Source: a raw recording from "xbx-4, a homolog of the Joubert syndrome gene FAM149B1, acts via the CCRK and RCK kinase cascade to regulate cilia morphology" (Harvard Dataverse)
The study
The authors study XBX-4, the worm homolog of the Joubert syndrome protein FAM149B1, in sensory cilia. The deposit holds time-lapses of GFP-tagged XBX-4 in AWA, amphid and phasmid cilia, in wild type and in mutants of dyf-18 (the worm's CCRK kinase), with kymographs and particle velocity measurements.

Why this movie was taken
It is one of several wild-type AWA recordings, for comparison with dyf-18 mutants. All recordings were deposited, including those filed as not moving or discarded, so movement should not be assumed here. It shows a live worm's head at the cilia of the AWA olfactory neuron. Grey is XBX-4::GFP, expressed from a gpa-4-derived promoter (promoter and tag order inferred from the file name); dendrites and tissue autofluorescence may also appear. Single plane, one channel, 512 x 512 px, 0.133 µm per pixel; 214 frames, 0.301 s apart, 0 to 64.1 s. No stimulus is recorded; age, immobilisation and orientation are unknown. Frames are lightly smoothed, with fixed contrast (gamma 0.54; bright spots may clip) and no bleach correction. The stack was probably motion-aligned, so shifting black edges and whole-image jumps or rotations can be artefacts.

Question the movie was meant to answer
Where is XBX-4::GFP in wild-type AWA cilia, and does any of the signal move along them during the recording?

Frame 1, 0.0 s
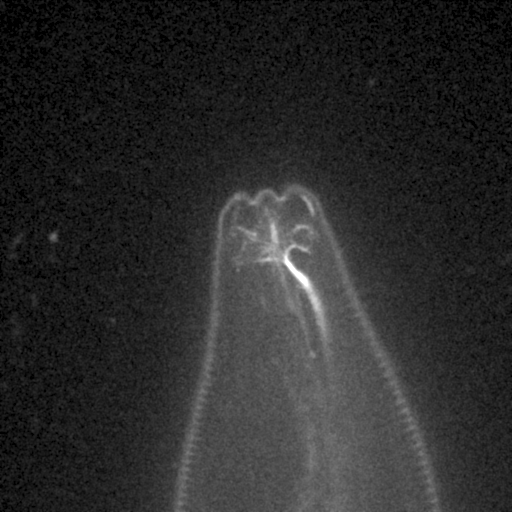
The AWA olfactory neurons, one on each side of the head, each send a dendrite to the nose, where it ends in a cilium. Known AWA anatomy is a microtubule-based trunk that divides into many fine branches, spreading membrane and odorant receptors near the mouth. In worm cilia generally, kinesin-2 motors carry intraflagellar transport (IFT) trains outward and dynein returns them. CCRK-family kinases such as DYF-18 help regulate ciliary length and transport, and human FAM149B1 has been linked to CCRK. The recording asks whether XBX-4 is ciliary in wild-type AWA and whether it travels, as IFT cargo might, or stays in place.

At the start, XBX-4::GFP fills a long stretch of one probable AWA trunk. The protein is strongest just behind a curled branch and fades toward the dendrite, through enrichment, overlap or the trunk leaving focus. Finer processes fan out near the mouth, so XBX-4 probably reaches the branches, although some central lines could be mouth-lining autofluorescence. A fainter strand ends posteriorly in a small bead, perhaps the base of the other AWA cilium. The ridged body outline is cuticle. The signal is nearly continuous, and its clipped core could hide particles; one frame cannot show transport.

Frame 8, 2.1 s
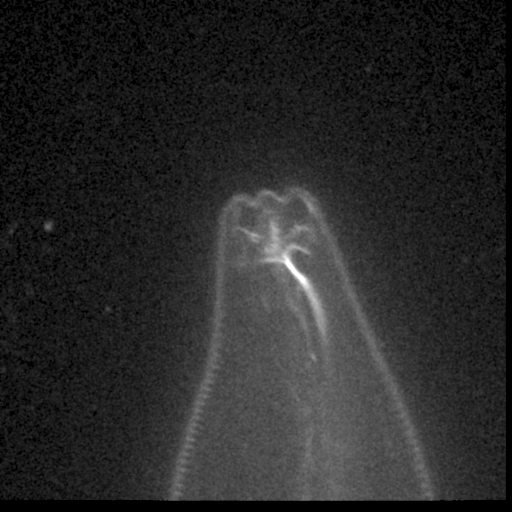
The worm's head probably drew back slightly and tilted, while XBX-4 kept the same overall distribution in the AWA cilia. In the last second or so, debris outside the animal shifts about 1.5 µm forward relative to the aligned head, as expected if the nose retracted and alignment cancelled the motion. The fan near the mouth softens, its faintest processes fade, and the nose outline blurs, so a focus change explains this better than XBX-4 leaving the branches.

XBX-4 stays strongest in the distal trunk and still tapers toward the dendrite. The small bead at the end of the fainter strand also holds its place, apart from a shift small enough to be residual head motion, which fits a fixed structure such as a ciliary base. Worm IFT typically covers 1–2 µm in this time, but no separate particle can be followed along the trunk. That does not exclude transport hidden within the continuous, clipped signal.

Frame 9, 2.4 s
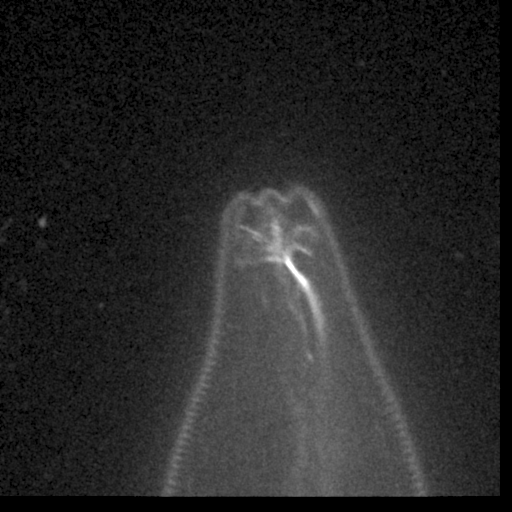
The worm's nose probably keeps drawing back, by about another half micrometre, while swinging sideways by nearly a micrometre toward the side of the bright trunk, carrying the AWA cilia with it. In the aligned view the posterior head shifts the opposite way along with the debris outside, while the nose tip leans toward the trunk side. Asymmetric contraction of head muscles could produce this small bend on top of the retraction, although some passive drift is possible.

The trunk's proximal end and the bead shift the same way by about half a micrometre, mostly across the cilium's axis, so they are being carried by the head rather than transported along a cilium. A faint process on the far side of the fan becomes clearer again, supporting the earlier view that focus, not loss of XBX-4, had dimmed the branches.

XBX-4 keeps its distal enrichment. IFT would probably cover only 0.2–0.4 µm in this interval, too little to separate from head motion here.

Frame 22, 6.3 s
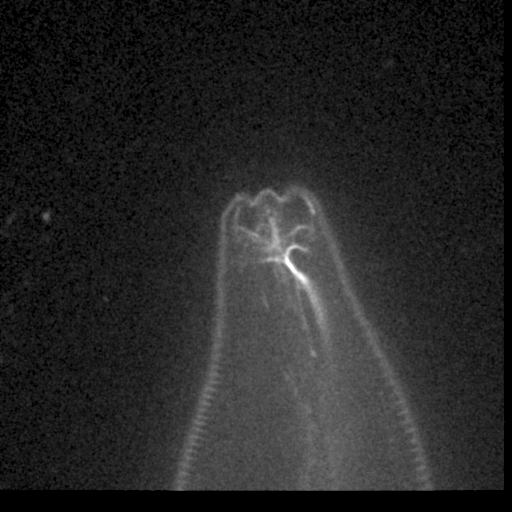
The AWA trunk and its curled distal branch come back into one focal plane, showing XBX-4 running without a break from the trunk into the branch. The curve sharpens between 2.4 and 3.0 s and then persists. Filling that gap of roughly 2 µm by transport would take several times typical IFT speed, and the branch was visible at the start, so head movement explains this better than XBX-4 arriving. The nose retracts quickly by about a micrometre in the same step, and by 1.3 µm before it stops at about 3.3 s, completing a retraction of some 3.5 µm that began near 1.2 s.

The posterior head then swings toward the trunk side by about 1.5–2 µm while the nose stays aligned, partly reversing the earlier bend. The bead and proximal trunk move with it. The proximal trunk dims by more than a quarter and becomes broader, as expected if it tilts out of focus; bleaching over these few seconds is probably a smaller part. XBX-4 otherwise keeps its distal enrichment. IFT could cover 2–4 µm in this time, yet no distinct particle can be followed in the trunk, where the continuous signal could hide one.

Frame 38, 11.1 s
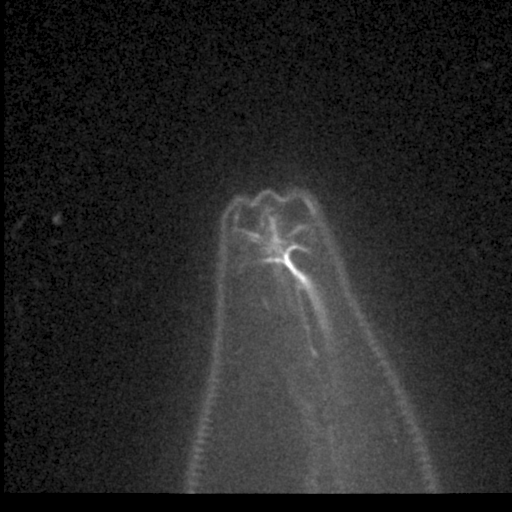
The worm's nose probably flicked sideways by about a micrometre, away from the bright trunk's side, after several seconds of near stillness. Until 10.2 s the head and outside debris hold nearly steady; by 11.1 s, debris and posterior head have shifted together toward the trunk side relative to the aligned nose. Brief, asymmetric head-muscle contraction fits this pace, and it reverses the bend seen at 2.4 s.

XBX-4 stays put through this: the enrichment behind the curled branch, the branch itself and the fading proximal trunk persist. The bead shifts about 0.4–0.5 µm sideways with the flick, in the same direction as the posterior head, and ends within about 0.2 µm of its place at 6.3 s. It is carried by the head, which further supports a fixed structure, possibly a ciliary base. A thin process opposite the curled branch can now be traced farther across the head, more likely a focal change than XBX-4 arriving there.

IFT could cover several micrometres here, yet no particle can be followed. The faint strand looks uneven, but its patches show no consistent progress.

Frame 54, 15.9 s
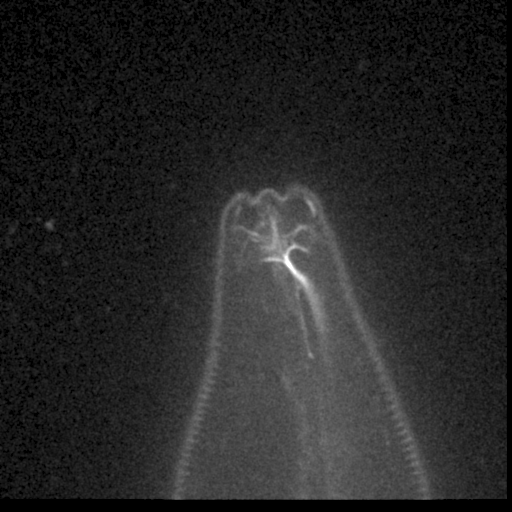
The worm's nose probably eased forward and swung back toward the bright trunk's side, each by about a micrometre, largely undoing the flick seen at 11.1 s. Little happens for about a second; then the posterior head and outside debris drift the opposite way relative to the aligned nose over roughly four seconds. This is slower than the flick, which suggests head muscles relaxing or gently contracting on one side, although passive drift remains possible.

XBX-4 stays concentrated in the distal trunk and curled branch. The bead shifts about half a micrometre, mostly sideways with the surrounding head, so it is not travelling along the cilium. Its strand now looks smoother and more continuous, so the earlier unevenness is weak evidence for particles. The thin process opposite the curled branch shortens again while other branch tips sharpen, fitting a tilt through focus better than XBX-4 redistributing. IFT could cover several micrometres here, yet no particle can be followed.

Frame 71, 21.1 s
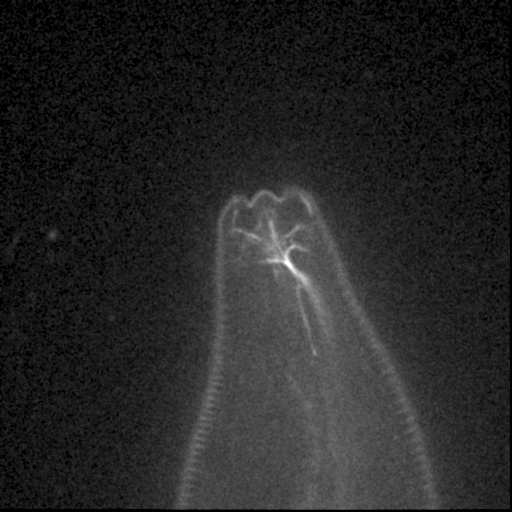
The worm's nose pushed forward by a little over a micrometre, largely in one movement. The aligned head and outside debris hold nearly steady until 17.8 s; by 19.3 s the debris has shifted rearward past the nose, and it then almost stays there. The nose hardly moves sideways during this push, and leans away from the bright trunk's side by only about 0.3 µm, mostly after 20 s. The posterior head bends by about a micrometre toward the trunk side over the interval, partly with the push and partly later. Extension with weak one-sided head-muscle activity is a plausible cause, although passive slippage is possible.

This movement brings the AWA branches into better focus. The process opposite the curled branch sharpens, and the central one now appears to run into the trunk, strengthening the case for XBX-4 in the branches, although overlap could mimic a junction. The proximal trunk softens at the same time, fitting tilt rather than XBX-4 moving outward. The bead shifts about 0.7 µm, mostly sideways with the posterior head and in more than one step, as a fixed structure would. No particle can be followed, though IFT could cover 2.5–5 µm.

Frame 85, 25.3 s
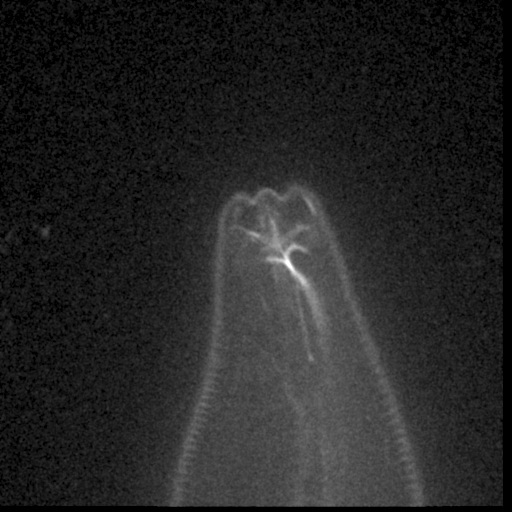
The worm's nose probably swung back toward the bright trunk's side by nearly a micrometre, more than undoing the small lean present at 21.1 s, and began to draw back by about half a micrometre. The head and outside debris stay almost steady until about 24 s, then move mainly between 24.7 and 25.3 s, when the posterior head and debris shift roughly 0.7–1.2 µm away from the trunk side relative to the aligned nose. A contraction on one side of the head, or release on the other, fits this speed, although passive drift cannot be excluded.

The bead and its strand shift rearward as well as sideways, by about 0.9 µm in total. Midline tissue behind them appears to move similarly, so head deformation or tilt explains this better than retrograde transport.

The proximal trunk sharpens as the process opposite the curled branch fades at its tip, reversing the focus change at 21.1 s rather than showing XBX-4 flowing between them. XBX-4 keeps its distal enrichment, and no particle can be followed, even during the nearly still first three seconds.

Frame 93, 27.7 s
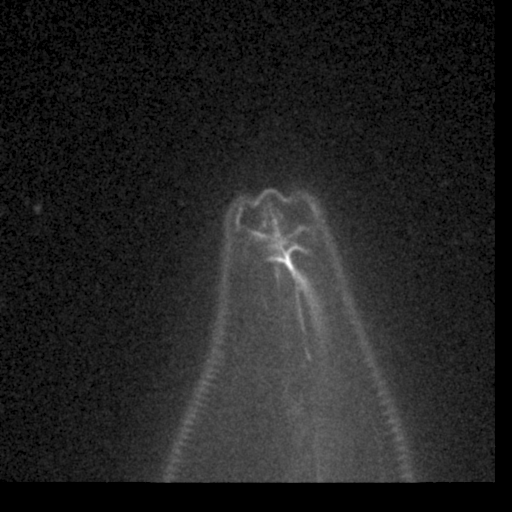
The worm's nose draws back about 3 µm over 2.4 s, as far and as fast as in its first retraction between 1.2 and 3.3 s, while swinging about a micrometre toward the bright trunk's side. It retracts fairly steadily and slows at the end. Outside debris moves with the recording's border as alignment follows the nose, so the animal moved, not the stage. Muscle shortening behind the nose is probable, although passive slippage could contribute.

The AWA cilia travel with the nose as a unit. XBX-4 keeps its distal enrichment, and the bead stays within about half a micrometre of its earlier place relative to the trunk while the head moves six times farther, again fitting a fixed ciliary structure.

One lip edge sharpens as the opposite one fades, and the process opposite the curled branch loses its outer end while the proximal trunk softens, so the head probably tilted or rolled rather than XBX-4 redistributing. The strand looks patchy again, but no patch can be followed, though IFT could cover 1–2.5 µm.

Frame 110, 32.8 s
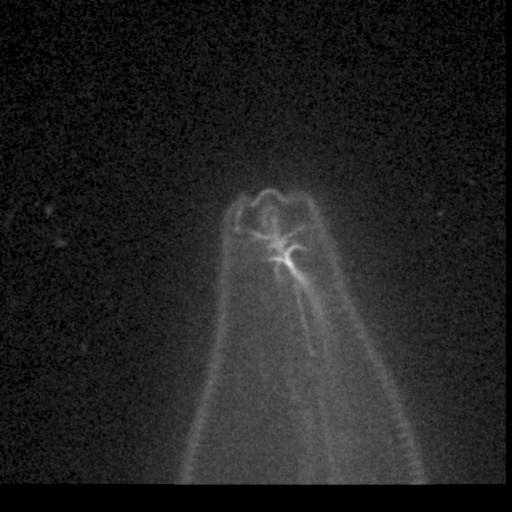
The worm's nose probably eased forward by about a micrometre until about 29.5 s, held nearly still for a couple of seconds, then swung away from the bright trunk's side by nearly a micrometre after 31.9 s, drawing back slightly. Outside debris moves with the recording's border, so the animal moved. The posterior head shifts 1–2 µm toward the trunk side relative to the aligned nose, repeating the earlier bends; a brief asymmetric head-muscle contraction is the likely cause.

The bead drifts forward by about 0.3 µm as the nose advances, then stays within about 0.2 µm from 29.8 s until the swing, roughly two seconds in which IFT could cover 1–2.5 µm. That strengthens the case for a fixed structure. It then shifts about 0.4 µm forward and sideways in the same step as the head bend.

The central process near the mouth blurs and the proximal trunk dims and broadens, while a thin line behind it sharpens, possibly a dendrite entering focus. XBX-4 stays distally enriched; the strand is smooth or patchy at different moments, but no patch progresses.

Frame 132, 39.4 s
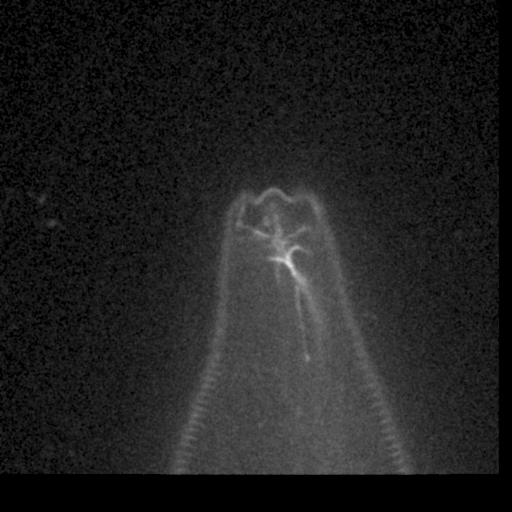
The worm's nose probably drew back slowly by about 1.4 µm, mostly after 34.9 s, while rocking sideways. It swings toward the bright trunk's side by 34.9 s, largely returns by 37.3 s, then swings that way again after 38.2 s by about a micrometre, with the posterior head shifting 1.5–2 µm the other way relative to the aligned nose. Gentle shortening plus alternating one-sided head-muscle activity fits, although passive drift remains possible.

The bead shifts about 0.7 µm rearward and as much sideways, most of it after 37.3 s and largely undoing its earlier shift. It therefore follows the head's bending or tilt rather than retrograde transport.

The central process and the branch tips on both sides sharpen while the probable dendrite line fades, so focus explains this better than XBX-4 arriving. XBX-4 stays enriched in the distal trunk. IFT could cover several micrometres of the roughly 9 µm strand, yet no patch can be followed.

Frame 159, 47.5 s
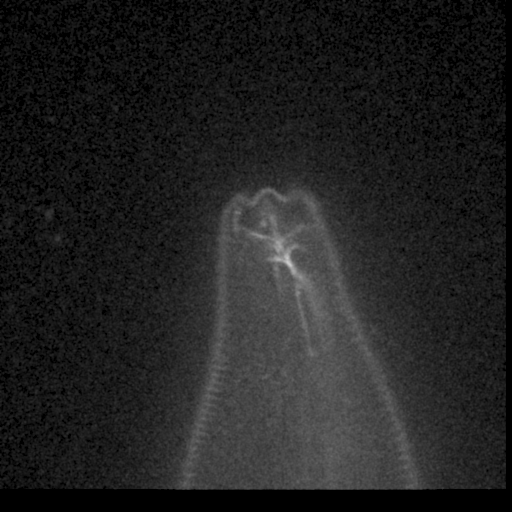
The worm's nose probably pushed forward by about 2 µm and swung away from the bright trunk's side by about a micrometre, mostly after 46.3 s. Before that it only rocks, with a brief swing of just over half a micrometre at 42.1 s that reverses by 43.3 s. Outside debris moves with the recording's border, and the posterior head shifts about 1–1.5 µm toward the trunk side relative to the aligned nose. Renewed extension with one-sided head-muscle activity fits, although passive slippage is possible.

The bead shifts by 0.5–0.9 µm and back with these swings, ending sideways and forward by about 0.6 µm each way, so it is carried with the head and still behaves as a fixed structure. A patch about two-thirds of the way along its strand appears at nearly the same place at 40.9 and 44.8 s, suggesting a fixed irregularity rather than a travelling particle.

At the last swing the curled branch dims while the central fan stays clear and the probable dendrite line lengthens, which tilt explains better than XBX-4 moving. The distal trunk, by contrast, had already been fading gradually over the preceding seconds, so bleaching probably contributes there.

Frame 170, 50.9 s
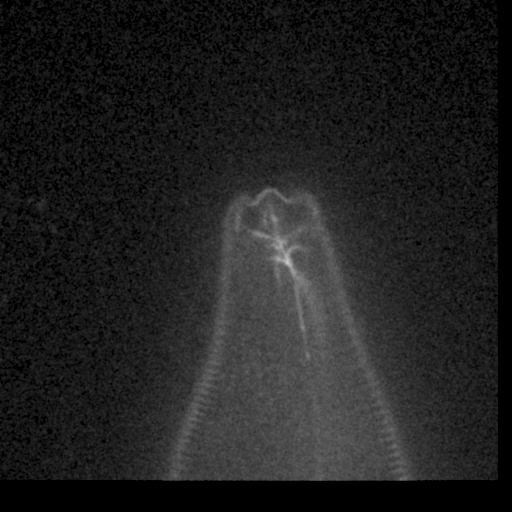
The worm's nose probably held near its forward position, after easing out about another half micrometre, then drew back nearly 2 µm after 49.7 s. In the same step it swung about 1.2 µm toward the bright trunk's side, undoing the previous lean. Outside debris moves with the recording's border while the posterior head shifts about 1–1.7 µm away from the trunk side relative to the aligned nose. Muscle shortening, stronger on one side, fits this speed, though passive slippage remains possible.

The bead drifts nearly half a micrometre at first, then shifts about 0.9 µm in the swing, mostly sideways and slightly rearward, in the same direction as the posterior head; the bend carries it. Its strand looks broken at 49.4 s and more continuous by 50.9 s, with a brighter stretch again ending about two-thirds of the way along. That recurrence favours a fixed irregularity over a travelling particle.

The probable dendrite line shortens as the central process sharpens, fitting tilt. XBX-4 stays distally enriched, and no patch can be followed, though IFT could cover 1.5–3.5 µm.

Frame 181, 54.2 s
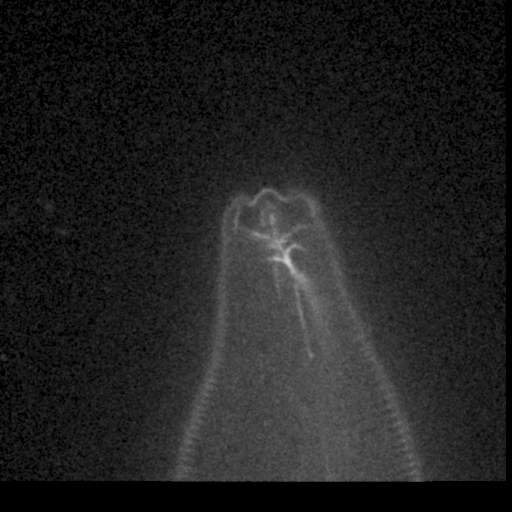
The worm's nose probably swung away from the bright trunk's side by about a micrometre, undoing the previous swing with little net advance or retraction. The nose holds its trunk-side lean until about 52.1 s, swings quickest by 53.0 s, then eases further. Outside debris moves with the recording's border, and the posterior head shifts 1–1.7 µm toward the trunk side relative to the aligned nose, so one-sided head-muscle activity remains the likely cause.

The bead first drifts about 0.4 µm, then moves back about 0.7 µm sideways with that swing, ending about 0.4 µm from its starting place, as expected of a fixed structure. At 52.4 and 53.0 s a faint spot on its strand stays nearly 4 µm ahead of it, at much the same place as the earlier patches, then blends into a smoother strand; this again favours a fixed irregularity over an IFT particle.

The distal trunk brightens sharply between about 51.5 and 52.1 s, while the head is at its furthest lean toward the trunk side, and partly fades again by 54.2 s. The curled branch also ends clearer than at 47.5 s. Signal that returns along the trunk within two or three frames fits a tilt into focus rather than XBX-4 arriving, and means that part of the earlier dimming was not bleaching. No particle can be followed.

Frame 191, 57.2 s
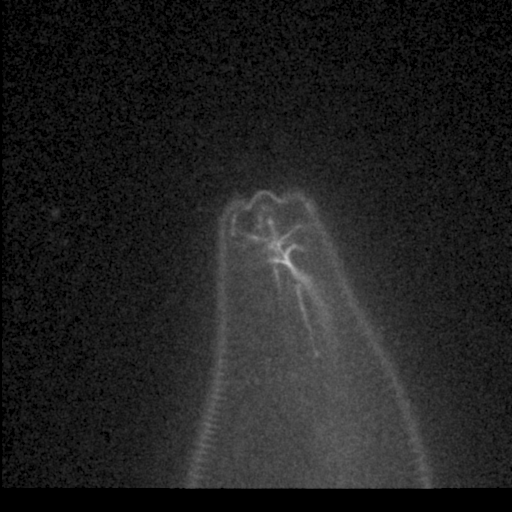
The worm's nose probably eased forward by nearly a micrometre between about 55.1 and 56.3 s, then swung farther away from the bright trunk's side by about as much after 56.6 s. Outside debris and the recording's border shift rearward first and sideways later. In that last step the posterior head moves about 1–1.5 µm toward the trunk side relative to the aligned nose, extending the previous lean. One-sided head-muscle activity remains likely.

The bead stays within about 0.2 µm until the swing, then shifts about 0.6 µm, almost entirely sideways with the head, so it still behaves as a fixed structure. Its strand's brighter stretch again ends 3.5–4 µm ahead of it, including during the still period when IFT could cover 1–2.5 µm. This strengthens the case for a fixed irregularity.

The distal trunk dims slightly and the probable dendrite line fades, while the short strand behind the branches and the trunk-side branch sharpen, fitting tilt rather than XBX-4 redistributing. No particle can be followed.

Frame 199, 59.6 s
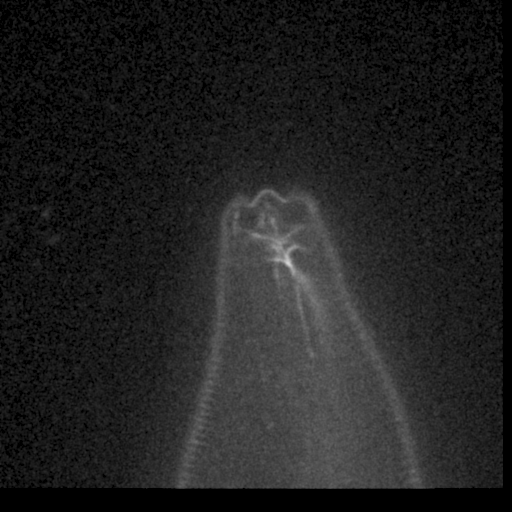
The worm's nose probably swung back toward the bright trunk's side by about 1.2–1.5 µm, undoing the lean that had built up by 57.2 s, with little advance or retraction. It moves in two steps, mainly between 57.5 and 58.4 s and again after 59.3 s, with little motion between. Outside debris shifts sideways with the recording's border, and the posterior head moves 1–1.7 µm away from the trunk side relative to the aligned nose. Alternating one-sided head-muscle activity remains likely, though passive drift is possible.

The bead shifts about 0.6 µm in the same two steps, almost purely sideways, so the head carries it. The strand's brighter stretch still ends roughly 3.5–4 µm ahead of the bead when a gap shows, at 58.1 and 59.3 s for instance, although IFT could cover 1–2.5 µm. This again favours a fixed irregularity.

The trunk-side branch and short strand soften while the process opposite the curled branch stands out more, fitting tilt. XBX-4 stays distally enriched, and no particle can be followed.

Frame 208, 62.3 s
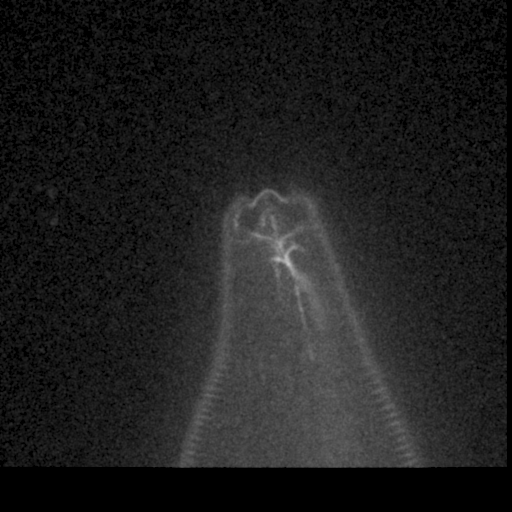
The worm's nose draws back about 2.5 µm, much like the retraction by 27.7 s. It first completes its swing toward the bright trunk's side, by about 0.4 µm until 60.2 s, then retracts fairly steadily and slows at the end, while swinging nearly a micrometre the other way. Outside debris shifts forward with the recording's border relative to the aligned nose. Muscle shortening behind the nose is probable; passive slippage could contribute.

The AWA cilia travel back with the nose as a unit. The bead stays within about 0.3 µm, even though the head moves nearly ten times farther, which fits a fixed ciliary structure. The strand's brighter stretch still ends roughly 3.5–4 µm ahead of it at 60.5, 60.8, 61.4 and 62.3 s, although IFT could cover 1–2.5 µm in that time, so a fixed irregularity remains the better reading.

Cuticle ridges appear along the trunk-side edge, and the curled branch stands out slightly more, so the head probably tilted or rolled. XBX-4 stays distally enriched, and no particle can be followed.

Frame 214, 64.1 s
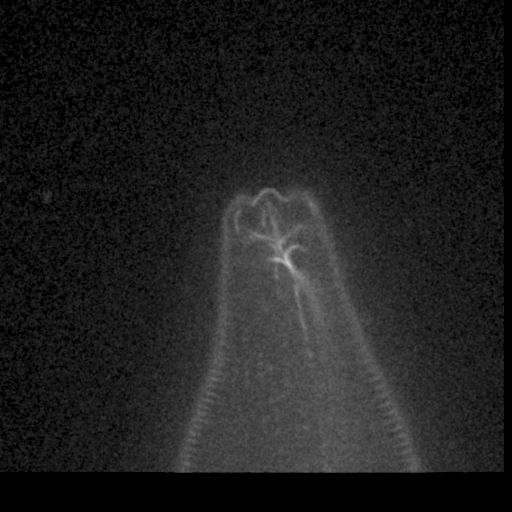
The worm's nose probably swings toward the bright trunk's side by about 0.4 µm around 63.2 s, then eases forward by about 0.6 µm, recovering only part of its retraction. Outside debris and the recording's border shift accordingly. Relaxing head muscles could explain this, though passive slippage is possible.

The bead shifts less than half a micrometre, mostly late, with the head. The strand's brighter stretch still ends about 3.7 µm ahead of the bead in every one of the last frames, including 64.1 s, and only a fainter, variable signal bridges the rest. The border has now kept its place for the whole interval, time for IFT to cover 1–2 µm, so it is probably a fixed feature of this cilium, such as a change in structure or depth along its length.

The strand behind the branches shortens and the proximal trunk stays soft while the central process clears, again fitting tilt. Over 64 s, XBX-4 therefore stays in the probable AWA trunk and branches, distally enriched. No particle was resolved moving. The signal no longer clips by this stage, so it is head motion, blur of the proximal trunk and the continuous signal that could still hide IFT.

